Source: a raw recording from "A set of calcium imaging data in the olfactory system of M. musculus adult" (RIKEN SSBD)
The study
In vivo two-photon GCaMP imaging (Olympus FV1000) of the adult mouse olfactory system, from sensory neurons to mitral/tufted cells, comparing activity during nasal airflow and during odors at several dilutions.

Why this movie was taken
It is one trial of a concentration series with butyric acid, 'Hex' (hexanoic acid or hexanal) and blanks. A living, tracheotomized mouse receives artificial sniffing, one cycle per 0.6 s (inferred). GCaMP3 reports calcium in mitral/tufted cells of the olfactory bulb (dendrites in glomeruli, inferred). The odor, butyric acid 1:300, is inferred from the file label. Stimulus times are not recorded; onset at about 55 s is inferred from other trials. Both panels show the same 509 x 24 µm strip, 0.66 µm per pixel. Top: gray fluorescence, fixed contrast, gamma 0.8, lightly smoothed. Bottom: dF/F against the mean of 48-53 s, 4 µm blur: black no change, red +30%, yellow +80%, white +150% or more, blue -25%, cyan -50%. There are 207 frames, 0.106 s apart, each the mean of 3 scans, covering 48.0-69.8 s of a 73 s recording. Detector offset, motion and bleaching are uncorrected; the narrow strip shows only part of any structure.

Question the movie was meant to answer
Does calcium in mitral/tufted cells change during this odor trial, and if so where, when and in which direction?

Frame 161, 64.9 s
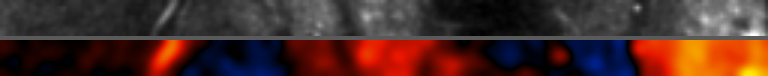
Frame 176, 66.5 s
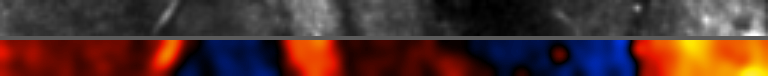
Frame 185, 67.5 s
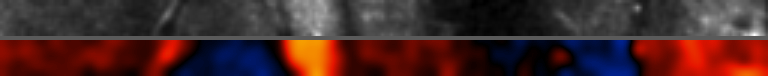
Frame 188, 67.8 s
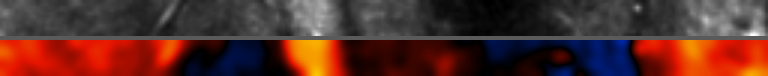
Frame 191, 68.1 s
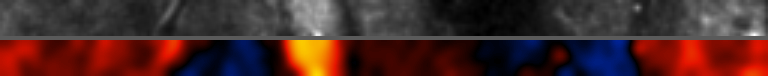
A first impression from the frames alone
Two silent glomeruli return together with growing sniff-paced bursts seconds after offset, skipping the one between them. Seen in frames: the seam-side tuft grows from near baseline at about 64.7 s to 80-90% by 69.8 s, and the outer cells grow to 50-65%. The territory between them, which had responded to the odor at up to about 60%, stays about 5% low. The bursts are still not declining when the movie ends. Accumulating GCaMP3 calcium explains part of the growth, but rising troughs alone do not explain the start after about 3 s of quiet. Shared selective drive, release from inhibition, recovery from adaptation or lingering odor are all possible. The blank trial lacks this return.

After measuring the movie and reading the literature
Some smell units fire again after odor ends
In one mouse with pumped sniffing, two olfactory bulb territories that answered butyric acid strongly and then fell quiet began firing with every sniff again about 3-4 seconds after the odor seemed to end; one of them did so in all four odor trials (weakly in one), the other in two of four, and neither in the single blank trial.

The tests that would settle the cause cannot be run: there is no stimulus or odor-sensor trace, no receptor-terminal imaging, and no repeat of this trial. What follows separates what is seen from what is inferred, for one mouse and one trial per condition.

Each glomerulus gathers one receptor type, and mitral/tufted dendrites there normally follow each pumped sniff. Here two territories answered butyric acid (1:300) massively, collapsed while odor was still on, and stayed quiet after the apparent offset near 61.5 s. From about 64.5 s they fired with each sniff again. The tuft rose from -5.5% to peaks of 86%; the outer cells reached a mean of 34% and were still rising at the end, while the territory between did not return. The tuft leads and the outer cells grow later, so 'together' is loose. Deconvolved drive grows throughout in the outer cells but not clearly in the tuft after 66 s.

Processing is unlikely to have produced it. Shift is at most 0.3 pixel and no frame repeats. Averaging three scans (0.106 s) leaves about six samples per 0.6 s sniff. The 4 um blur is far narrower than the territories, and all ten sub-areas of the two returning territories show it in the less-smoothed gray panel. The strip shows only part of each territory, so 'glomerulus' is inferred. The excerpt ends at 69.8 s, so when the bursts stop is unknown.

The tuft returns in 4 of 4 odor trials (weakly in Hex 1:8100), the outer cells in 2 of 4, both clearly in the same trial in 2 of 4, and neither in the one blank. Of 13 strongly responding territory-trials, 6 of 9 that had collapsed during odor later rose, against 0 of 4 that had not (p = 0.07, cutoffs set afterwards). Three collapsed cases did not return, two of them the territory between.

The best reading, about 45% and untested, is that over-driven receptor neurons or relays recover while traces of odor linger. The prolonged activity of the right territory after the stronger butyric acid fits this; the sharp shut-off at 370-420 um limits how much odor remains. Release from inhibition is the main rival (28%), supported by a dip before the return in all four odor trials. An enhanced airflow response remains possible because sniff phase was unstable to the assumed pump frequency. 

OFF responses in juxtaglomerular neurons are the nearest known result opened; mitral-cell off-responses and habituation are also known. The delayed, sniff-paced build-up was not found in print, but the probable source paper could not be read and may plot it.

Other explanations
Release from inhibition or post-inhibitory rebound (about 28%). For: tuft dips 8-15% below baseline in 4 of 4 odor trials before returning (blank minimum -5%); tuft onset 63.9-65.3 s. Against: several seconds of growth is slow for intrinsic rebound; between and mid-right in Bua300 also lose their rhythm without returning.
Enhanced airflow response (about 12%). For: in Hex100 returned outer bursts have near-resting phase (-35 before, +69 in odor, -12 after). In Bua300 phase is later than at rest against a neighbour (tuft -47 to +48, +27; outer -16 to +81, +52), but with an extrapolated pump clock the late shift shrinks to about 35-90 degrees depending on assumed frequency, so phase does not exclude it. Against: amplitude 4-5 times rest.
Second odor or flow change at 64-65 s (about 8%). For: no stimulus trace; the blank itself shows a small 55-61 s response, so valve effects exist. Against: the blank shows nothing at 64-65 s; onset varies by odor and territory.
Indicator summation alone (about 2%): rejected for start after quiet; deconvolution leaves tuft growth after 66 s unproven.
Motion, focus, display (about 3%): shift at most 0.3 pixel, no repeated frames.
Other (about 2%).

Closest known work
Passages, not whole papers, were read in all of these.
Nearest: PMC3578271, opened: mouse juxtaglomerular neurons with calcium OFF responses that follow offset when duration changes. Same: excitation at odor offset. Differs: interneurons, no described gap and sniff-by-sniff growth. 
PMC4219419, opened: mitral cells occasionally show off-responses (citing Davison and Katz 2007; Kato 2012); none in almost 1000 external tufted cell-odor pairs. Differs: no delayed growing return described. 
PMC6397952, opened: some mitral/tufted cells respond to concentration decrements; single-sniff scale. 
PMC4585128, opened: glomerular habituation reflects reduced peripheral input; recovery takes minutes, much slower than here. 
PMC8059884, opened: adapting, facilitating, biphasic glutamate drive; no delayed second response in passages read. 
PMC5960692, opened: fly receptor and projection neurons have post-odor glomerular patterns unlike the odor pattern; no sniffing. 
PMC6882960, opened: rebound after odor in rat anterior olfactory nucleus. 
PMC3610170, opened: offset responses from sniff bursts in awake mice; unlikely with a pump. 
PMC5890244, PMC8127944, PMC8578712, PMC5517565, opened: nothing matching in passages read. 
Left as new: the gap of seconds, the sniff-paced build-up, and dependence on odor, dilution and territory, in one mouse.

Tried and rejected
Gray-panel dF/F is inflated by the display black level; colour-panel values used, with gray as a check on blur. Motion, repeats, saturation checked. Deconvolution: outer drive grows, tuft drive does not clearly grow after 66 s. Phase against an extrapolated pump clock is unstable: 0.004 Hz moves late phases by about 20-25 degrees. The rule 'collapse predicts return' has 3 exceptions of 9 and Fisher p = 0.07. Both-territory return fails in 2 of 3 other odor trials.

